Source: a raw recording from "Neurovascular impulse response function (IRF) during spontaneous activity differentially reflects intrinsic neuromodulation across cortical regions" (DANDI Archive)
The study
The authors use widefield imaging of dorsal cortex in awake, head-fixed mice during spontaneous activity, and ask whether the coupling between neuronal activity and haemodynamics depends on neuromodulators such as norepinephrine and acetylcholine.

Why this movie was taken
It is one of several control recordings with a mutant GRAB-NE sensor designed not to respond to norepinephrine, to compare with working-sensor recordings. Female C57BL/6 mouse, resting, no stimulus; cranial windows over both hemispheres, anterior up (picture may be rotated or mirrored). Left panel: mutant GRAB-NE fluorescence, corrected by the authors for haemoglobin absorption (vessel artefacts can remain). Right panel: total haemoglobin from reflectance, i.e. blood volume. Both show the same field as change from each pixel's clip median: brighter is more, darker is less (GRAB -3.0 to +3.2% dF/F; haemoglobin -3.6 to +3.7 uM). Outside the exposed cortex is black. The clip covers 54 s (181 frames) of a longer 10 Hz recording; every 6th frame is used with one interpolated between, so very fast changes are lost. Smoothed; single cells not resolved; no motion or bleaching correction by the movie makers; calcium not shown; scale not recorded. In 2 s means, pupil was 61-65% of eye diameter (recording median 66); body movement was highest at 6-8, 46-48 and 52-54 s. An unselected excerpt, possibly uneventful.

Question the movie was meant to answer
How do the mutant-sensor signal and blood volume vary over space and time at rest, and does the sensor signal vary with blood volume or behaviour?

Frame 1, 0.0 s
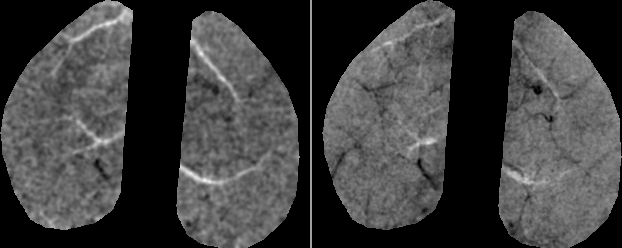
The dorsal cortex of an awake mouse is being watched at rest through windows over both hemispheres. Its neurons and astrocytes are fed by pial arteries that dive into the tissue and drained by surface veins. Arterial smooth muscle sets how much blood enters: it relaxes with local activity and, from other work, can constrict with norepinephrine (PMC12516802) released by locus coeruleus axons, which spread widely through cortex and track arousal. Here the GRAB-NE sensor is mutated so that it should not respond to norepinephrine, so any structured signal should reflect blood absorption, movement, or other non-norepinephrine effects. Total haemoglobin reports blood volume directly.

At this moment the tissue between vessels sits modestly below its clip median in both signals, by about 0.5 uM and 0.5% on both sides, so the two hemispheres share the same slightly blood-poor state. The vessels differ: fine, branching, partly winding vessels hold less blood than their median, and are probably pial arteries in a relatively constricted phase, while several larger trunks running toward the midline, probably veins, hold more. The mutant sensor is brightest along many of these same trunks, which most likely shows incompletely corrected haemoglobin absorption or slight vessel displacement, not transmitter release. A single frame cannot separate these, or show any link to behaviour.

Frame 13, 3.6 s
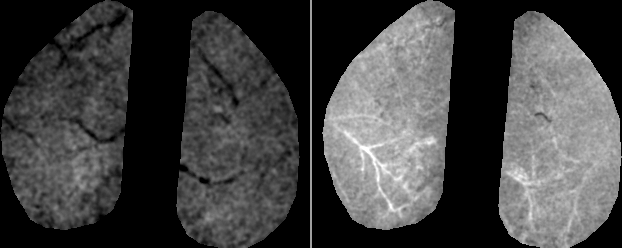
Pial arteries are dilating, and both hemispheres are filling with blood after a brief emptying. Total haemoglobin first fell for about 2 s, most clearly in medial cortex, while fine surface vessels held still less blood. Between 2.4 and 3.6 s tissue blood volume rose on both sides, and a branching tree filled strongly in the posterior cortex of one hemisphere. It tapers from the lateral edge toward the midline, as middle cerebral artery branches do. Vessels in the opposite posterior cortex filled more weakly. Smooth muscle probably relaxed, perhaps after local activity, but calcium is not shown.

The mutant sensor brightened slightly, then dimmed, darkening medially along with blood volume but falling widely as blood later rose; a posterior patch near the dilated arteries stayed brighter. The large trunks turned dark in the sensor signal even where their haemoglobin stayed high, so blood volume alone cannot explain that signal. Imperfect correction for oxygenation, slight movement or flavin autofluorescence are candidates.

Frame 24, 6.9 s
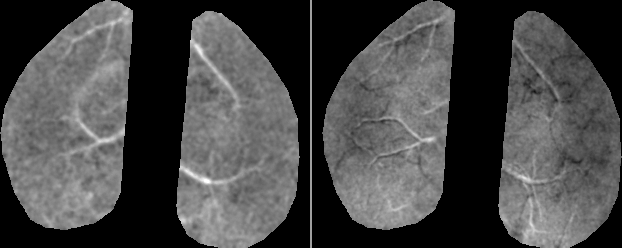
Pial arteries are now constricting as the mouse enters one of its most active periods (6-8 s). The posterior arterial tree first partly emptied, then both hemispheres refilled to a peak of about 1.3 uM at 6.0 s, including a medial anterior patch of small vessels. By 6.9 s, blood volume had dropped across anterior and lateral cortex, and fine branches there, including vessels in that patch, held less than their median. Posterior and medial cortex kept more blood, and the large trunks, probably veins, stayed full. Arousal-linked norepinephrine could drive such constriction, but this movie cannot show it.

The mutant sensor rose from about 1% below median at 4.8 s to 0.5% above at 6.0 s, forming roughly mirrored arcs in both hemispheres that faded as the trunks became brightest. It therefore rose with blood volume and was slipping back toward median as tissue emptied, opposite to what uncorrected absorption would do. The mirrored arcs suggest activity-related flavin fluorescence or a regional error in the haemoglobin correction. Paired light and dark edges along the trunks' haemoglobin signal suggest brain displacement as the mouse moves.

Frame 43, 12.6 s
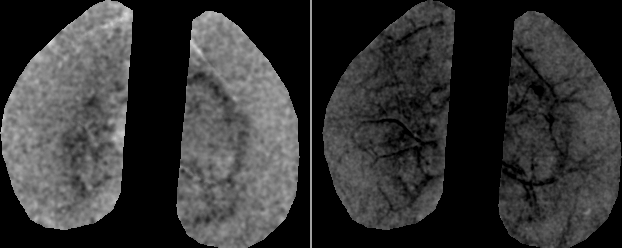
The cortex emptied and refilled twice and has now emptied again, probably through alternating arterial constriction and dilation. By 7.8 s, during the movement period, blood volume had fallen about 1.9 uM below median in both hemispheres. The large trunks flipped from full to low within 0.6 s, fast for passive venous drainage, and their paired edges were the strongest so far, so brain movement or a pressure change probably contributes. By 8.4-8.7 s, a branching, probably arterial network filled in the medial cortex of one hemisphere, with weaker medial filling opposite. At 9.6 s, medial tissue on both sides stayed full while that network faded, as expected when dilated arteries feed a downstream bed. Both hemispheres dropped sharply at 10.2 s, recovered to just above median at 11.4 s, and by 12.6 s reached their lowest so far, about 2 uM below median, especially medially.

The mutant sensor was broadly bright in the first emptying, suggesting residual haemoglobin absorption or a movement effect, but not in this one: at 12.6 s lateral cortex is only slightly bright while roughly mirrored medial zones are dark where blood is lowest. Medially it had also brightened with the 9.6 s refilling. Local overcorrection or flavin metabolism could explain the medial zones; movement alone fits poorly.

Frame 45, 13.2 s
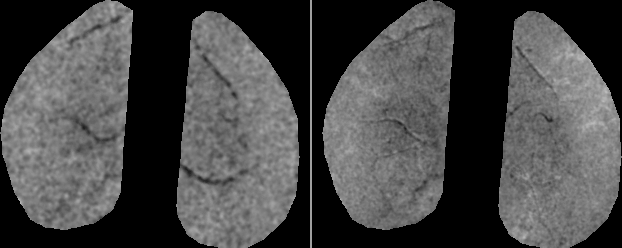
Both hemispheres are refilling, probably because arterial smooth muscle is relaxing again after the constriction. Within 0.6 s, total haemoglobin rose from well below median to near it almost everywhere. Lateral anterior cortex in one hemisphere led, with its fine branches, probably arterial, now above median. Medial cortex lagged, and a short winding vessel there still holds little blood. A rise this fast and widespread on both sides may also include a pressure change; paired light and dark edges along an oblique vessel in the other hemisphere suggest slight brain displacement.

The mutant sensor's dark medial zones faded as blood returned, while lateral cortex dimmed slightly and the large trunks turned sharply dark. Signal and blood volume thus moved together medially but oppositely along trunks. Poorly corrected absorption, including changing venous oxygenation, probably explains the trunks; the medial recovery fits overcorrection or flavin metabolism. Neither requires norepinephrine, and this interval lies outside the listed movement peaks.

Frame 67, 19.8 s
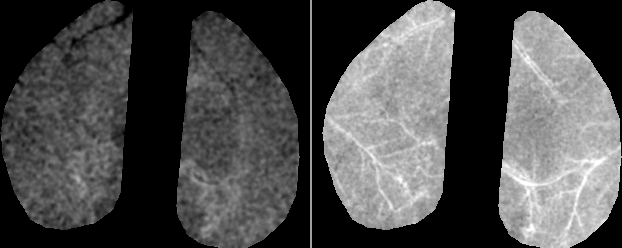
The cortex has mounted another large blood-volume surge, about 1.4 uM above median and comparable to the one at 6.0 s, with pial arteries dilating first and the tissue and probable veins filling after them. The refill at 13.2 s was interrupted: both hemispheres dipped at 13.8 s, medial cortex stayed blood-poor at 14.4 s while lateral cortex recovered, and all was full by 15.0 s before slipping below median at 17.4 s. By 18.6 s, tapering trees entering from the lateral edge, probably middle cerebral branches, had filled in both hemispheres. After a brief dip the curved posterior trunk filled only by 19.8 s, while an arterial side branch was fainter than before and tissue rose further. That delay supports calling the trunk a vein. Such bilateral dilation suggests a shared drive to smooth muscle, neural or systemic; it falls outside the listed movement peaks.

The mutant sensor dimmed across most cortex as blood rose, consistent with undercorrected absorption, although it was also dark during the 14.4 s emptying. Posterior patches near the dilated arteries stayed brighter, perhaps from local overcorrection or flavin metabolism. The trunks darkened before filling, so changing venous oxygenation remains plausible.

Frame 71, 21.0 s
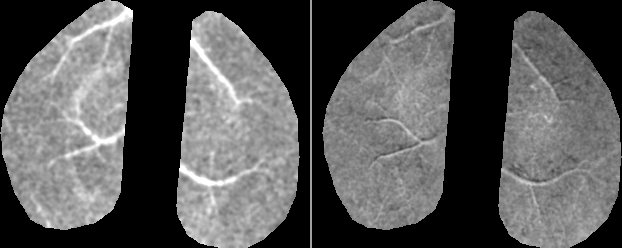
The blood-volume surge has peaked and collapsed, probably because arterial smooth muscle is constricting again. Tissue rose further to about 2 uM above median at 20.4 s, the largest filling so far, by which time the posterior arterial tree in one hemisphere no longer stood out as sharply, and in both medial cortices fine vessels filled late, including a winding one. By 21.0 s tissue was back near median almost everywhere, lowest in anterior lateral cortex of one hemisphere, with medial patches retaining blood. A fall of about 2 uM in 0.6 s may include a pressure change, and strong paired edges along the veins show that the brain was displaced too.

The mutant sensor formed roughly mirrored arcs by 20.4 s, while blood volume was still high, so falling absorption alone cannot explain them; flavin fluorescence or regional overcorrection are candidates. The trunks then turned from dark to brightest, repeating the arcs-then-trunks order of 5.4-6.9 s. Body movement is only moderately raised here, but whisking in the 20-22 s interval is the highest so far, so a behavioural link is not excluded. Displacement, or well-oxygenated blood reaching the veins after dilation, might contribute to the bright trunks.

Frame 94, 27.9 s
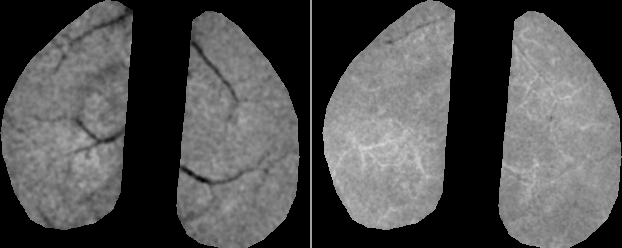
The cortex has emptied, filled, emptied and refilled since the last surge, probably through alternating arterial constriction and dilation. Both hemispheres fell about 1 uM below median at 21.6 s, then filled at 22.8 s, most strongly medially, about 1.7 uM above median. By 23.4-24.0 s they had emptied again, lowest in lateral cortex at first, and dark, branching posterior vessels mark probable constricted arteries while the large trunks kept blood. By 24.6 s one hemisphere had refilled to median while the other lagged by about 0.6 uM. Medial cortex and its winding vessels filled at 25.8-26.4 s and had faded by 27.0 s. Now both hemispheres are filling modestly above median and a posterior arterial network is filled in one, so smooth muscle tone is varying regionally as well as globally, outside the listed movement peaks.

The trunks held blood at both 23.4 and 24.6 s, yet turned from bright to very dark in the mutant sensor, again excluding volume alone; venous oxygenation or displacement remain candidates. At 25.8-26.4 s the sensor was slightly below median overall despite medial filling, but filled winding vessels and the arc beside them brightened, favouring local overcorrection there. The posterior patch, dark during constriction and bright now, fits overcorrection or flavin metabolism.

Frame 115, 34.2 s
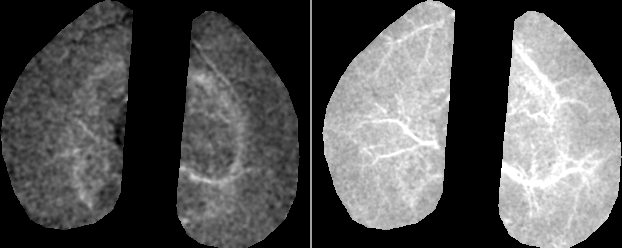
Arteries have dilated repeatedly, and the latest dilation has filled the cortex about as much as the 20.4 s surge, slightly more in one hemisphere. Medial cortex first fell back toward median at 28.8-29.4 s while lateral cortex and a posterior patch stayed full. By 30.0 s, tapering trees from both lateral edges had engorged while most large trunks barely filled, supporting their identities as arteries and veins. Both beds had emptied by 31.2-31.8 s. One hemisphere then refilled at 32.4 s, to about 0.9 uM, through a lateral tree and its winding medial branch, while the other reached only 0.4 uM. After a dip at 33.0 s, arteries and tissue on both sides filled by about 2 uM within 0.6 s, and the trunks stood out fully only at 34.2 s. That order suggests shared smooth-muscle relaxation with venous filling behind it, perhaps helped by a pressure rise. The listed movement peaks do not include this interval.

The mutant sensor formed faint arcs at 30.0 s, then bright trunks at 31.2 s. Now arcs are back as other tissue darkens. Arcs have repeatedly accompanied high blood volume, suggesting regional overcorrection beside wider undercorrection, or flavin metabolism. One full posterior trunk is bright but an anterior one dark, so no single volume relation fits.

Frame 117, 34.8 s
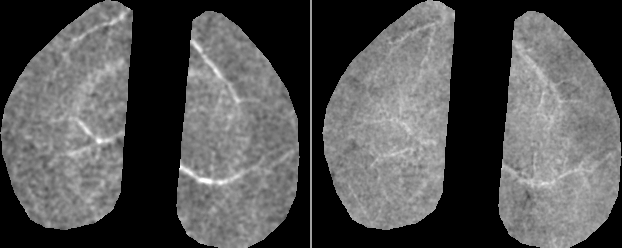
The cortex has lost most of its latest blood-volume surge within 0.6 s. Total haemoglobin fell on both sides from about 2 uM above median to about 0.6 uM, nearest to median in lateral cortex and lowest around a small posterior vessel in one hemisphere. Fine branches and the winding medial vessel emptied together with the large trunks, which now hold only slightly more than their median. Arterial constriction probably contributes, but arteries and veins falling together this fast suggests a venous or intracranial pressure change, or breathing-related swings undersampled here.

The mutant sensor brightened across tissue as blood left, as undercorrected absorption predicts. Its arcs faded, though one anterior arc persists, while the trunks became brightest; the anterior trunk that was dark reversed. This arcs-then-trunks order recurs outside the listed movement peaks, and follows the filling by about a second as before, favouring a haemodynamic origin for the trunk signal, such as volume plus venous oxygenation, over norepinephrine. The arcs remain unexplained; overcorrection or flavin metabolism is possible.

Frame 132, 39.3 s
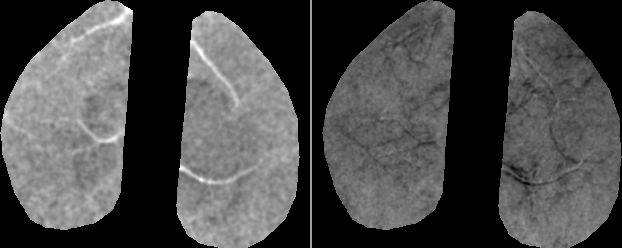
Arterial tone is now varying locally as well as globally. By 35.4 s a branching, probably arterial network and its tissue had filled in the mid-lateral cortex of one hemisphere while the other emptied, leaving the two about 0.7 uM apart, with fine medial vessels falling furthest. A shared pressure or breathing change cannot explain that divergence. Both sides were low by 36.3 s and refilled by 37.2 s. By 38.4 s the anterior medial cortex of the other hemisphere was fullest, while some posterior medial vessels still held little blood, probably constricted. Now both hemispheres are emptying, about 0.8 uM below median, and their fine branches are narrow or blood-poor. Paired light and dark edges along the trunks again suggest slight displacement.

The mutant sensor dimmed in small medial and posterior patches where vessels emptied at 35.4 s, and formed an arc over the filling medial cortex at 38.4 s. Now it is bright broadly and along trunks but dark in roughly mirrored medial zones, as at 12.6 s. Blood volume is not clearly lower there, so regionally opposite correction errors or flavin metabolism fit better. The listed movement peaks lie elsewhere, although movement was mildly raised at 34-38 s.

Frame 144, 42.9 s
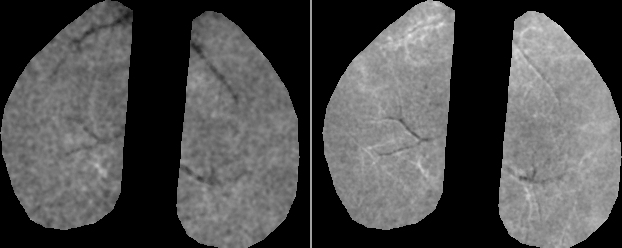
The cortex has gone through one of its deeper emptyings, about 1.8 uM below median at 40.2 s, and then refilled unevenly, with the sides ahead of medial cortex, probably as arteries relaxed. Near the low point medial tissue, winding vessels and large trunks held least blood. Lateral cortex recovered first, with a fine posterolateral vessel above median by 41.4 s, but medial cortex of one hemisphere recovered only partly at 40.8 s and dropped back to 2 uM below median at 41.4 s before filling. Anterior branches and a winding medial vessel filled by 42.3 s and a posterior medial branch by 42.9 s, while several posterior trunks remain low. Despite that interruption, the lateral lead and late trunks fit arterial inflow and delayed venous filling better than a uniform pressure change. It precedes the next listed movement peak.

The mutant sensor's dark medial zones became mirrored arcs roughly overlapping the blood-poor cortex, then faded as it refilled. Arcs thus appear with either sign, tracking local volume, which favours overcorrection, though flavin metabolism remains possible. Elsewhere the sensor dimmed as blood returned. The posterior trunks were already low in blood at 40.2 s, yet their sensor signal turned dark only by 40.8 s, again pointing to venous oxygenation or displacement.

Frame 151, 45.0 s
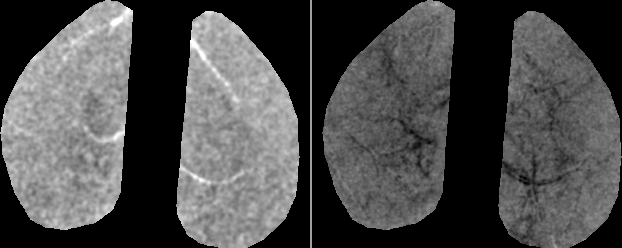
The cortex has filled to a brief peak and emptied again, probably as arterial dilation gave way to constriction. By 43.2 s both hemispheres held about 1.5 uM more blood than their median. In one, a tree entering from the lateral edge engorged laterally first, then along its winding medial and anterior branches by 43.8 s, supporting its identity as a middle cerebral artery branch. Blood then drained on both sides, to about 1 uM below median at 45.0 s, a moderate emptying in which winding fine vessels and posterior trunks held far less than their median, most markedly medially. Emptying began before the 46-48 s movement peak, though 2 s means cannot time movement onset.

The mutant sensor first brightened with the filling at 43.2 s, most in medial patches, dimmed by 43.8 s while blood was still high, then brightened broadly as it left. Its relation to blood volume thus changed sign within one swing. The trunks turned from dark to brightest by 44.4 s, before their haemoglobin reached its low at 45.0 s, which again excludes volume alone and fits oxygenated blood reaching veins after dilation, or displacement. A dark medial zone reappeared within blood-poor cortex, consistent with local overcorrection or flavin metabolism.

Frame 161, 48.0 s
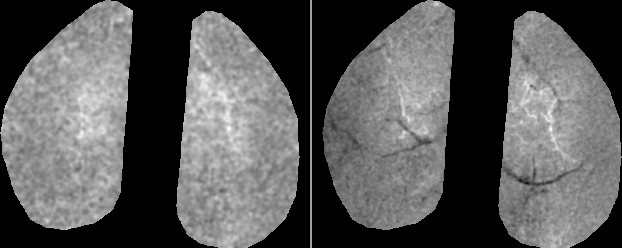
Arteries have relaxed from lateral to medial cortex again, so the emptied tissue refills as the dilation travels. In one hemisphere a mid-lateral branch and a posterior medial branch were above median by 45.6 s, while medial tissue stayed blood-poor on both sides. Anterior cortex filled by 47.1 s. By 48.0 s winding medial vessels were engorged bilaterally, while lateral cortex in that hemisphere had fallen below median, probably as constriction followed the dilation. Posterior trunks stayed low, as lagging veins would. This filling spans the 46-48 s movement peak, whereas the 6-8 s peak brought emptying, so movement has no consistent vascular signature here.

The mutant sensor dimmed broadly and briefly at 47.4 s with little change in blood volume, suggesting movement or oxygenation-related correction error. The two anterior trunks brightened together then, although one held more blood than its median and the other less. Now mirrored bright zones overlie blood-filled medial cortex, again favouring local overcorrection, with flavin metabolism possible.

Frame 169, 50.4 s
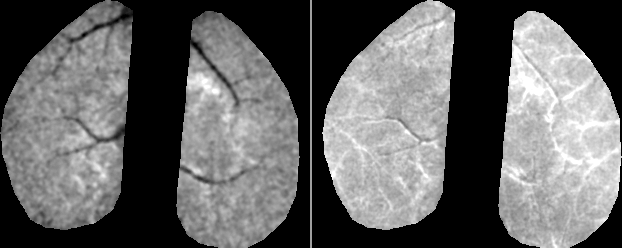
Pial arteries have completed one dilation and abruptly begun another. The medial dilation was already strong in one hemisphere's winding network at 48.0 s, ahead of the other side, and peaked in both at 48.6 s, about 3 uM above median in these vessels. Blood volume then fell, first and most deeply in lateral cortex, through 49.8 s, when lateral branches were still blood-poor. By 50.4 s tapering trees on both sides were engorged and tissue stood about 2 uM above median, with an anteromedial patch in one hemisphere very full, so the start of this filling is too fast to order here. A rise of almost 3 uM in 0.6 s may include a pressure change, but the trunks show mainly paired edges rather than uniform filling, which favours arterial relaxation plus slight displacement. It falls between the listed movement peaks.

The mutant sensor brightened broadly at 48.6 s, most along engorged medial vessels, and it is bright again in the anteromedial patch now, supporting local overcorrection. It dimmed broadly at 49.2 s as blood left and rises slightly in this surge, so general undercorrection of absorption does not hold consistently. The trunks were bright after the medial dilation and turned very dark by 50.4 s, consistent with changing venous oxygenation or displacement.

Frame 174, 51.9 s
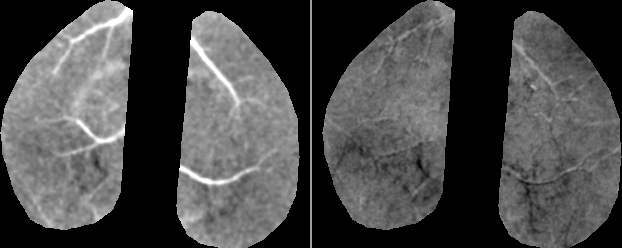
The dilation has passed from arteries to veins, produced the largest blood-volume surge so far, and is ending. At 50.4 s the arterial trees were already engorged; by 51.0 s tissue and large trunks had filled too, with cortex about 2.6 uM above median on both sides and most in the anteromedial cortex of one hemisphere. By 51.6 s the lateral branches had faded and tissue had fallen to about 0.9 uM, while the trunks stayed full. This order supports the arterial explanation for the surge. At 51.9 s both hemispheres are emptying, deepest posteriorly, where dark branching vessels are probably constricted arteries. A steep fall like this may also include a pressure change. Blood was already leaving before the 52-54 s movement peak.

The mutant sensor formed mirrored arcs by 50.7-51.0 s, then its trunks turned from dark to brightest, repeating the earlier sequence. The trunks kept brightening as their haemoglobin fell, consistent with oxygenated blood reaching veins or with displacement. Posterior patches dim where blood is falling most, fitting local overcorrection. An arc in one hemisphere persists, but its medial cortex was still above median at 51.6 s, so it gives no separate evidence for flavin metabolism.

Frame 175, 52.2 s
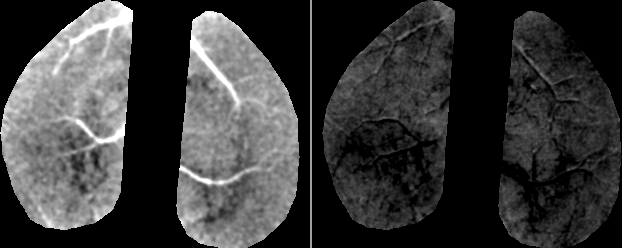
The whole cortex has lost blood abruptly as the mouse enters its 52-54 s movement peak, reaching the deepest emptying so far. Within about 0.6 s total haemoglobin fell some 3.3 uM, to 2.4 uM below median on both sides, in tissue, fine vessels and trunks alike, deepest posteriorly, where the constricted-looking branches now merge with blood-poor tissue. A short winding vessel that was still full has also emptied. Constriction was probably under way, but it is unlikely to drain every compartment at once. A pressure change or brain shift probably adds to it: in other work intracranial pressure rises with movement in head-fixed mice (PMC8802326), and here strong paired edges along the trunks support displacement. The 2 s means cannot show whether movement came first.

The mutant sensor brightened across anterior and lateral cortex, as undercorrected absorption predicts, while posterior and anteromedial patches darkened on both sides. The last arc faded as its blood left, which fits local overcorrection more simply than flavin metabolism. The trunks stayed bright despite losing blood.

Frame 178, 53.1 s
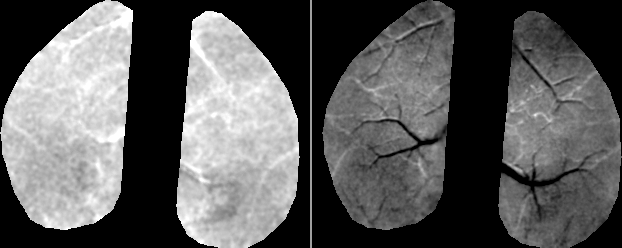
Arterial smooth muscle is probably relaxing again, so arteries and tissue refill during the 52-54 s movement peak while the veins remain drained. Total haemoglobin rose from its 52.2 s minimum but was still about 1.5 uM below median at 52.8 s, with anterior and medial tissue ahead in one hemisphere and posterior tissue lagging on both sides. Winding medial vessels and a fine posterior medial branch stand out brighter than the tissue around them. The posterior trunks and their tributaries stay far below median. In other work large draining veins lose haemoglobin early in locomotion, before cortex fills (PMC11931294), which would fit, but the trunks' paired edges are among the strongest of the clip, so displacement contributes too.

The mutant sensor brightened across nearly all cortex to 2.3% above median at 52.8 s, by far its largest excursion so far, and eased slightly by 53.1 s. It rose as blood returned, opposite to undercorrected absorption. Movement, oxygenation errors, lagging overcorrection or flavin metabolism could explain it, and it need not mean norepinephrine release. In other work inert GFP also brightens by about 1% at locomotion onset (PMC12119086), so a working sensor could show a similar rise that mimics arousal-linked release. Filled winding vessels are bright and blood-poor posterior patches remain relatively dark, again favouring local overcorrection.

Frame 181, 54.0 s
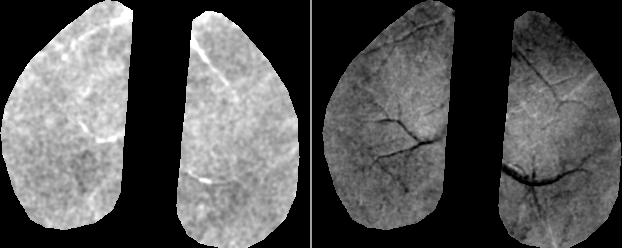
The brief refilling has peaked and given way to emptying, probably because arterial smooth muscle is constricting again during the 52-54 s movement peak. Winding medial vessels on both sides and the fine posterior medial branch were fullest at 53.4 s, when tissue was back at median, then faded. By 54.0 s tissue had fallen about 0.9 uM below median, furthest in lateral, anterior and posterior cortex, while medial cortex kept more blood. The posterior trunks regained some blood at 53.4 s and lost it again, and remain low; a persistent bright edge beside one shows displacement too.

The mutant sensor eased across cortex from 53.4 to 54.0 s as tissue emptied, opposite to undercorrected absorption, yet stays about 1.5% above median. Its trunk signal nearly vanished at 53.4 s, as the trunks partly refilled, and was strong again 0.6 s later, so venous oxygenation, displacement and undersampled breathing or pressure swings cannot be separated. A raised sensor signal has now accompanied each listed movement peak, at 7.8, 48.6 and 52.8 s, but similar smaller rises occurred at other times, so movement probably contributes without being the only source. None of this requires norepinephrine.

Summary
Pial arteries feed the dorsal cortex and veins drain it; smooth muscle tone sets arterial inflow. In this resting mouse, total haemoglobin rose and fell repeatedly in both hemispheres, probably through alternating arterial dilation and constriction. Large fillings came at 20.4, 34.2 and 51.0 s (about 2.0-2.6 uM above median), with smaller ones at 6.0, 19.8, 30.0 and 43.2 s; deep emptyings came at 7.8, 12.6, 40.2 and 52.2 s (about 1.8-2.4 uM below). The hemispheres moved almost together (correlation 0.97), so most control was shared, though they diverged by up to 0.7 uM, as at 35.4 s. Several fillings showed lateral trees first, and medial tissue or trunks later. Changes of 2-3 uM within 0.6 s, the true sampling step, probably include pressure, breathing or displacement.

The mutant GRAB-NE signal also changed: its trunks flipped between dark and bright, mirrored medial arcs came and went, and most cortex brightened to 2.3% above median at 52.8 s. Imperfect haemoglobin correction, displacement and movement probably explain much of this. Flavin metabolism remains possible, and norepinephrine is not required.

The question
The movie answers partly. Blood volume varied widely, with global swings and some regional, vessel-by-vessel timing. The mutant signal varied too, but averaged over cortex it had no fixed relation to blood volume (correlation near zero), because the relation changes with place: negative in lateral and anterior cortex, down to about -0.6, and positive in the medial arcs, up to about 0.7. Most cortex dimmed during filling at 19.8 s and brightened during emptying at 34.8 s, yet filled medial vessels brightened at 48.6 and 50.4 s. Behaviour is suggestive: blood volume showed no consistent link to movement, but the sensor tended to be higher during and in the 2 s after more whisking and movement, and was raised at each movement peak. Twenty-seven 2 s means make this weak alone. However, in three other mutant recordings, one from this mouse, the sensor also followed movement, best about 2 s later (correlations 0.66-0.84). A movement-linked rise in a working sensor therefore cannot be read as norepinephrine without this control. Pupil barely varied here.

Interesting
1. Filling sometimes reached lateral before medial cortex (40.2-42.9, 45.6-48.0 s). This could be dilation conducted along middle cerebral branches, or neural activity spreading across cortex. Across the clip the lag is shorter than the 0.6 s sampling can resolve, so the order is a tendency and the mechanism uncertain. Measure lags at full frame rate against calcium, and image arteriole diameter.

2. Mirrored medial arcs appeared in the mutant signal, bright around fillings (20.4, 34.2, 51.0 s) and dark around emptyings (12.6, 41.4 s). Medial minus lateral sensor signal followed blood volume (correlation 0.66-0.80), and other mutant recordings show a similar central zone, so a regional error in the correction is my leading explanation; flavin metabolism could contribute. Their recurrence is fairly certain, their cause is not. Image GFP-only and sensor-free mice, and vary the correction coefficients by region.

3. Trunk mutant signal turned from dark to bright after fillings (21.0, 34.8, 51.6 s), following tissue blood volume by 0.6-1.2 s (correlation 0.56-0.59). Venous oxygenation, displacement or breathing-related pressure could cause this. I am confident of the flips and their order, and unsure of the cause. Separate oxy- and deoxyhaemoglobin, record breathing, and repeat after motion registration.

